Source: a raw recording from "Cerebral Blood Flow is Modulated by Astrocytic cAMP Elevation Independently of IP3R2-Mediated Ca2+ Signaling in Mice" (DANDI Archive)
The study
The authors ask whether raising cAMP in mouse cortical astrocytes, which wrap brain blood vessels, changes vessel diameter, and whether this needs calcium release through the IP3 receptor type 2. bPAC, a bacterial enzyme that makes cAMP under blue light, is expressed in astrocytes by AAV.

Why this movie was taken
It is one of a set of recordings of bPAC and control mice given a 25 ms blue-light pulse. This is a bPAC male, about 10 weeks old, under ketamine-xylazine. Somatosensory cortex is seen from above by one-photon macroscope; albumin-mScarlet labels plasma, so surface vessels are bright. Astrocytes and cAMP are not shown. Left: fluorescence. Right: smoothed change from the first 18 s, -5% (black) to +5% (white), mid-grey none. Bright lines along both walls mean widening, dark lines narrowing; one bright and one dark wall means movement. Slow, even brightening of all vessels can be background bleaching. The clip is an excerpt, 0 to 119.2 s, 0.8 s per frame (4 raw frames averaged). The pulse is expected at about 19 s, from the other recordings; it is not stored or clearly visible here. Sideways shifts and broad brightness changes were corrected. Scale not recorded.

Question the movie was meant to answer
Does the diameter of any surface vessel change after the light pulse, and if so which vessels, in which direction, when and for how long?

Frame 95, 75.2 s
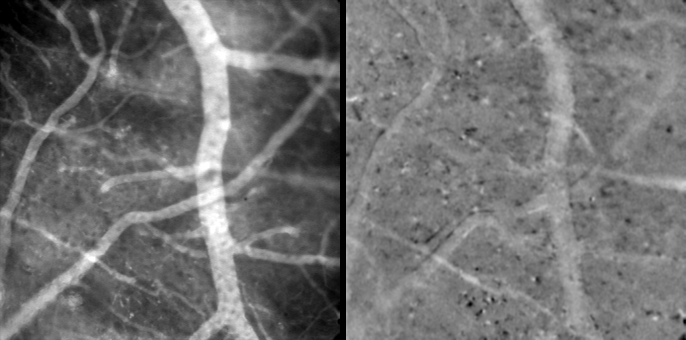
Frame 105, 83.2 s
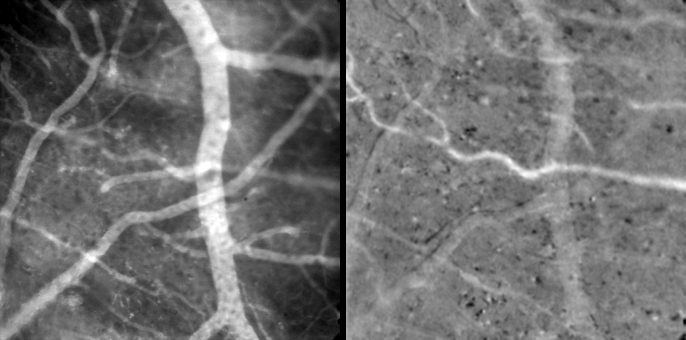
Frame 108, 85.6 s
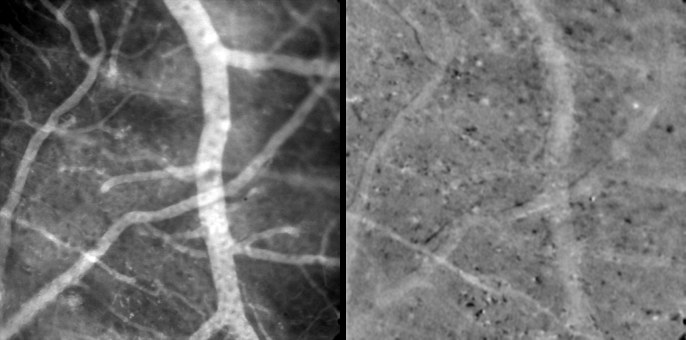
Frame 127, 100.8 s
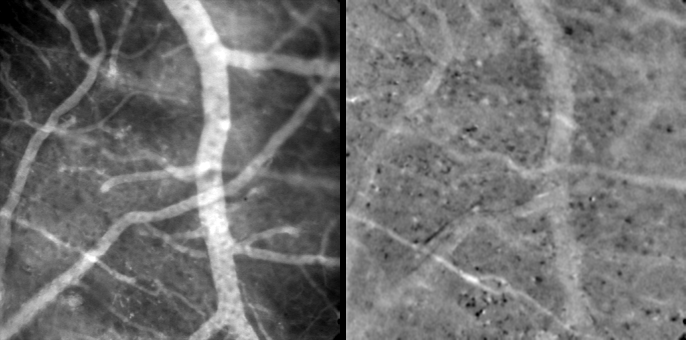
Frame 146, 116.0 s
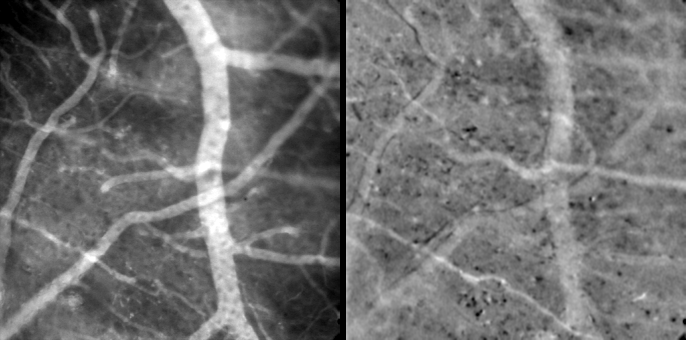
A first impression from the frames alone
A small branch switches between two routes and holds a plasma-rich bar across the trunk for about 25 s. Seen: the branch is dark at 3.2 s and bright as a curved arc at 13.6 and 30.4 s. At 74.4 to 83.2 s it shows as a short straight spur from the trunk edge, and it is gone at 84.8 to 88.0 s. From 91.2 to 116.0 s a bright bar sits across the trunk, beside it first an arc (91.2 s), then a small forked stub (95.2 to 104.8 s), then the full arc (108.8 to 116.0 s). All of it is absent at 119.2 s. The notes do not describe this vessel. Seconds-scale flicker does not explain a bar present in every sampled frame for about 25 s. Inference: plasma-rich blood is kept in one limb of a small loop or bridge while red cells take the other, so red-cell distribution at a fork has two semi-stable states. The bar looks stronger over the trunk than beside it. That would fit fewer red cells in an overlying vessel letting more trunk light through, so the branch probably lies above the trunk.

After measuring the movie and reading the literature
A tiny brain vessel seems to pause repeatedly
In two recordings of one mouse, a small brain surface vessel holds a fixed pattern of plasma and red cells for several to about 16 seconds at a time, most simply because its flow stops; it does not switch between two routes.

What could not be tested comes first. Blood speed was not measured, the raw 5 Hz frames were not available, and the source paper could not be found. The stalls below are therefore inferred, in one vessel of one mouse.

The first reader saw a small branch take two routes beside a broad cortical trunk and hold a plasma-rich bar across it. The bar is real, about 22 s long. The switching is not supported. In all 5 epochs compared, the 'straight spur', 'forked stub' and 'full arc' lie on one path within about 2 pixels. What changes is which stretch is bright.

The useful measurement is stillness. In 3 of 3 held epochs (frames 95-106, 119-132, 135-146) the frame-to-frame change of the limb is about that of empty tissue (0.89, 1.05 and 0.92 times control). The pattern stays the same within each epoch (correlation 0.96-0.99) and differs from at least one other epoch. Long quiet runs are more frequent than in time-shuffled data (p 0.0004), and the winding venule keeps flickering. The simplest reading is that flow stopped and blood stayed in place. Two results weaken it: frames 66-72 are just as quiet without a special pattern, and a steady stream averaged over 0.8 s could also look still. The reversed brightness order along the path argues against that stream, unless side branches are unresolved.

The same vessel behaves likewise in rec_16129971: 3 runs meet the noise criterion (frames 3-18, 63-70, 110-116), the first before the expected light pulse. Two other holds seen by eye are above noise (1.51 and 1.89 times control). The reference for that movie includes the first hold, which can add beading to later frames. Averaging, registration and excerpting do not readily produce steps confined to one vessel, but the excerpts cut off what came before frame 1. No clear stall was found in one patch in each of three other-mouse movies; that is too little to show absence.

Repeated stalls are known in cortical capillaries. PMC10495839 is the nearest paper opened. Seeing one in a thin surface branch with a one-photon macroscope is a new case of a known kind.

One lead remains. Five of 7 hold endings are followed by an unusually dark, cell-rich limb. Against it, 10 of 12 dark frames in the main movie have no hold before them, and the shift test is weak there (p 0.09-0.21). PMC12340613 found no flux difference across stalls. Two-photon line scans over several stalls would decide it.

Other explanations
1. Two limbs with two semi-stable red-cell distributions (first reader), about 0.04. For: plateaus and steps. Against: one path in 5 of 5 epochs compared, no limb alternation. A second limb hidden below resolution is not excluded.
2. Steady perfusion by plasma-rich blood (plasma skimming) without a stop, about 0.13. For: bright, constant, and averaging cannot exclude it. Against: patchy patterns whose order reverses along an apparently unbranched path, and a black segment beside a bright one in rec_16129971 frames 63-78. Unresolved side branches would weaken this.
3. Registration, trunk-wall or reference residue, about 0.03. It explains fixed dark dots at the trunk edge, and in rec_16129971 some of the beading, because the reference (first 18 s) includes the frozen frames 1-20. It does not explain on/off steps beyond the trunk or the flat off-vessel controls.
4. bPAC or light effect: unlikely, untestable here. In rec_16129971 the first hold began before the expected pulse; in the main movie holds start more than 55 s after it.

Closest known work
Nearest opened: PMC10495839 (by keyword), two-photon stalls in mouse cortex. Same: red-cell shadows stationary between frames, a subset of capillaries stalling repeatedly, most stalls <8 s with longer ones. Differs: capillaries, individual red cells seen, many vessels.
PMC13334891 (review, by keyword): reports Erdener et al. 2019 (not opened), average stall about 15 s, up to a minute, more under isoflurane, the same vessels again a month later. Same durations; differs in method (OCT).
PMC12340613 (by keyword): no significant difference in red-cell flux before and after a stall. This does not support the dark-pulse idea, though its sampling was slower.
PMC4332216 (by keyword): rare, brief red-cell stops in adult mouse capillaries with labelled plasma still visible.
PMC6750893 (abstract only): red cells stabilise flow at capillary bifurcations; related to the first reader's idea, not this event.
Left as new: a one-photon view of it in one surface branch, and possibly the dark pulse on restart.

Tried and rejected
Two alternating limbs: not supported by ridge positions. Duplicate frames: none. Step detector and field-wide freeze detectors: not stall-specific, not used to count stalls. Freeze measure including the trunk: replaced by a limb-only measure. Not runnable here: raw 5 Hz frames, line scans, depth, source paper.

